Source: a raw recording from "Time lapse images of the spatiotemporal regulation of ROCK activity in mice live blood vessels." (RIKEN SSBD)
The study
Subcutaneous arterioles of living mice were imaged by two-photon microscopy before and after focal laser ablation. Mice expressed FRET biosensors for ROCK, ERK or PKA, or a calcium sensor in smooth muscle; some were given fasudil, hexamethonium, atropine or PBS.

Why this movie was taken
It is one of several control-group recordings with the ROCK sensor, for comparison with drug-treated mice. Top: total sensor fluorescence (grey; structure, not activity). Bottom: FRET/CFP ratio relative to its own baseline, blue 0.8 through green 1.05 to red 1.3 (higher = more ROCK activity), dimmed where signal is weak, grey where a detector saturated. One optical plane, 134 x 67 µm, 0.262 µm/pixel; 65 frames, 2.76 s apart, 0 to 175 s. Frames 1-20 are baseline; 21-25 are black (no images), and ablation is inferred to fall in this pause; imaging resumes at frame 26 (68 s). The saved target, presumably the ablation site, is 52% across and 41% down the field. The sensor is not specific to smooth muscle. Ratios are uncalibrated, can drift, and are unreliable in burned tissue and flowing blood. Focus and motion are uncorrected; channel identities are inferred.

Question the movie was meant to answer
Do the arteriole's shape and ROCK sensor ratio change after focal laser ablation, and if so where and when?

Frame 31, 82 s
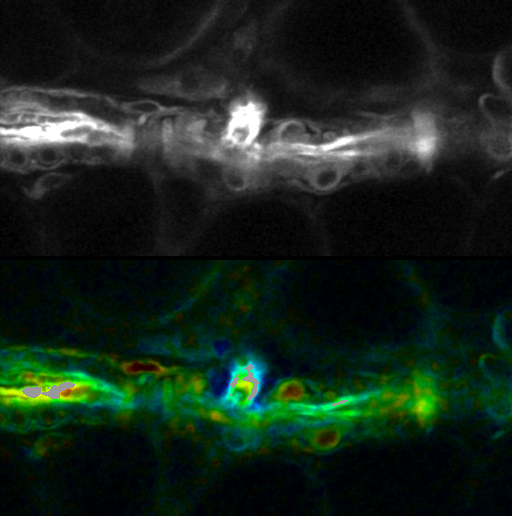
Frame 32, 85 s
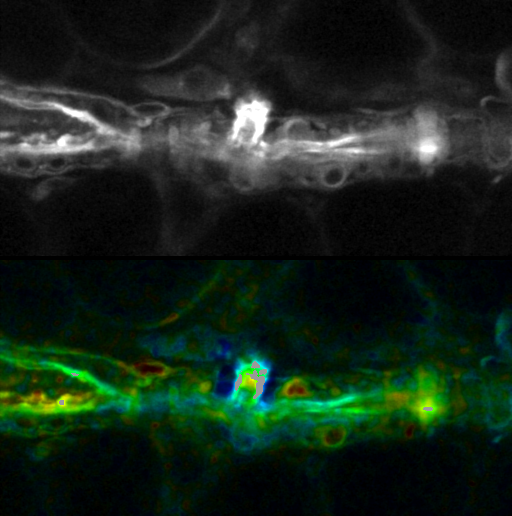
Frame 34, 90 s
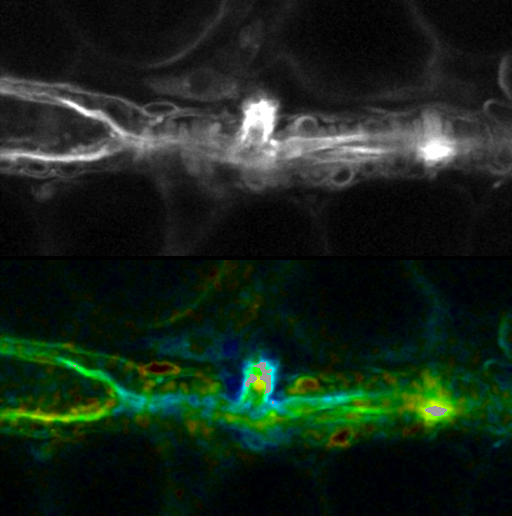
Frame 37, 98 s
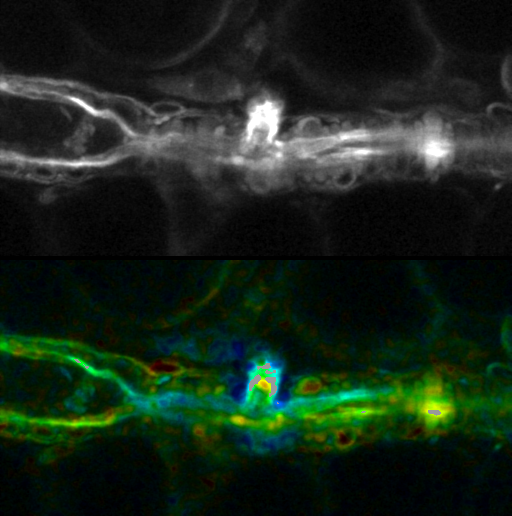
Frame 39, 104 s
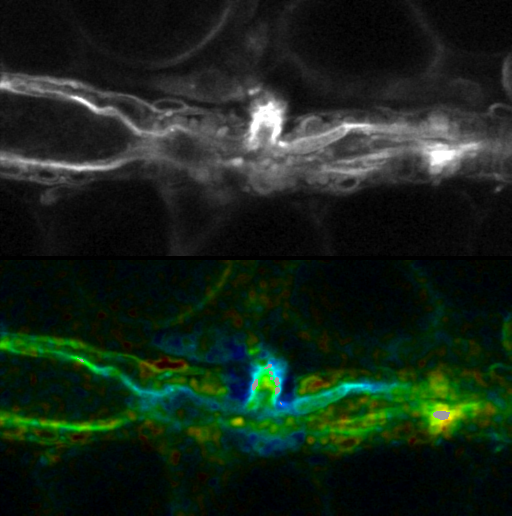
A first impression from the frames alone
Muscle opposite the burn appears to lose its dark nucleus and swell about 30 s after imaging resumes, as its sensor ratio falls. Seen: from 68 to about 93 s a ring-shaped cell with a dark centre lies under the burn. It is fuzzy at 98 s. From 104 s the same place holds filled, lobed, bulging profiles that stay so to 175 s. The ratio there is near baseline at 79 s, about 0.92 by 98 s, and lower later. The muscle-like cell just beyond keeps a dark nucleus in many later frames, so a plane shift does not fully explain the change. Known: dying cells can swell and let cytosolic protein into the nucleus. Inference: this may be delayed death or permeabilisation of muscle across the lumen from the burn, which would make its low ratio a viability signal and not falling ROCK activity. The delay suggests secondary injury (calcium overload, leaked contents, out-of-plane beam damage) instead of immediate burning.

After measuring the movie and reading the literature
Muscle opposite a vessel burn may be injured
After one side of a small artery is burned by laser, a short patch of muscle opposite shows a falling sensor signal in 4 of 6 movies, and in one cell of one movie the dark nucleus slowly fades; one untested explanation is that muscle cells wrap round the vessel, so these are far parts of the burned cells.

The tests that would settle the cause, namely a z-stack, a death dye and a phosphorylation-dead sensor, do not exist for these recordings. What follows is a pattern plus an inference.

After the upper wall was burned, one ring-shaped muscle profile with a dark nucleus is visible in the lower wall beneath the burn. Tracked through frames 26-65, its centre brightened from about 0.4 of rim brightness at 80-82 s to about 0.7-0.9 by 110-135 s. A cell about 23 um along the same wall stayed dark (0.20-0.43). But a second control cell beside the burn also lost nuclear contrast late, without a ratio fall. With one affected cell and one of two controls drifting, the nuclear fading is real in the pixels but weak evidence of injury. Swelling was seen, not measured.

The ratio evidence is stronger. The cell fell from about 1.05 to 0.93 between frames 29 and 31, before its nucleus faded, then to 0.85-0.88; the far cell rose. The affected stretch is 16-18 um long, sharp-edged and centred under the burn. Comparable patches lie at the target position in three of five other movies, so 4 of 6 in all; two could not be read. In the two measured, the ratio fell to about 0.87 within 40-50 s.

Arteriolar muscle cells wrap around the vessel, so a slice along it can cut one cell in both walls. The inner layer over the patch looks spared in two movies, a burned-side neighbour nearer the burn stays high, and the lining's own low-ratio strip runs lengthwise. Damage travelling within hoop-shaped cells would explain this. It remains untested.

Against it: in one movie other low-ratio bands lie along the same wall away from the burn, and one neighbour also ends low at very weak signal. In another the site was already bluish at baseline and the patch dimmed, so sensor loss cannot be excluded there.

Could the imaging have produced it? These are single planes without averaging over depth. Plane change can mimic nuclear filling, and motion was large. Smoothing and colour decoding from 8-bit panels blur edges and limit absolute ratios, and saturated pixels are missing. They do not readily explain a patch confined to the burn's axial position in four movies, though I chose the boxes by eye.

The source paper was not found; the nearest paper opened, PMC11548655, is in fibroblasts. The modest message is that wall-averaged ratios near a burn may mix injured and responding muscle.

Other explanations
1. Other muscle cells injured secondarily by leaked contents, heat or wall contact in spasm (about 20%). For: the vessel is collapsed at frame 26. Against: a cell about 13 um from the burn on the burned wall keeps a high ratio (1 cell), while the opposite cell about 17 um away falls; the inner layer looks spared in 2 movies.
2. Plane shift or a different profile moving in (about 15% for the ratio finding; about 40% for the nuclear fading). For: about 25 px motion in frames 31-36, change of the far nucleus's shape, late filling of the second control nucleus. Against: the ghost fades on after frame 38 when x is nearly stable; sharp ratio edges; recurrence.
3. True local fall of ROCK activity in live muscle (about 15%). For: this is the sensor's nominal meaning. Against: neighbours rise. Presence with fasudil does not decide it, as drug efficacy is unknown.
4. Haze from the burn (<5%). The filled cell is blue, the layer between it and the burn yellow-green.

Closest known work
Nearest opened: PMC11548655 (passages only), a ROCK sensor in fibroblasts whose activity rises with calcium. Same: a FRET sensor for ROCK. Differs: cultured cells; the passages read contain no arteriole, ablation or injury patch. Left as new, only within these searches: a low-ratio muscle patch across the lumen from a burn. Not opened: PMC12945098 (nuclear pores under stress and energy depletion), PMC9722793 (necroptosis FRET mouse), PMC4188025 (two-photon calcium FRET in ear arterioles). Nuclear entry of cytosolic protein in injured cells is, from memory only, a known phenomenon.

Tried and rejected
Automated outer-edge kymograph was usable for 191229_3c but failed for 191212_4a, where the edge finder jumped to other tissue; tracked boxes, placed by hand on the visible patch and so not blind, replaced it. Fixed-spot nuclear values after frame 54 rejected for drift. 191229_1a_re rejected because different tissue is in plane after ablation; atropine because the saturated burn covers both walls. Fasudil read by eye. Searches for injury and nuclear-entry precedents found nothing on point.

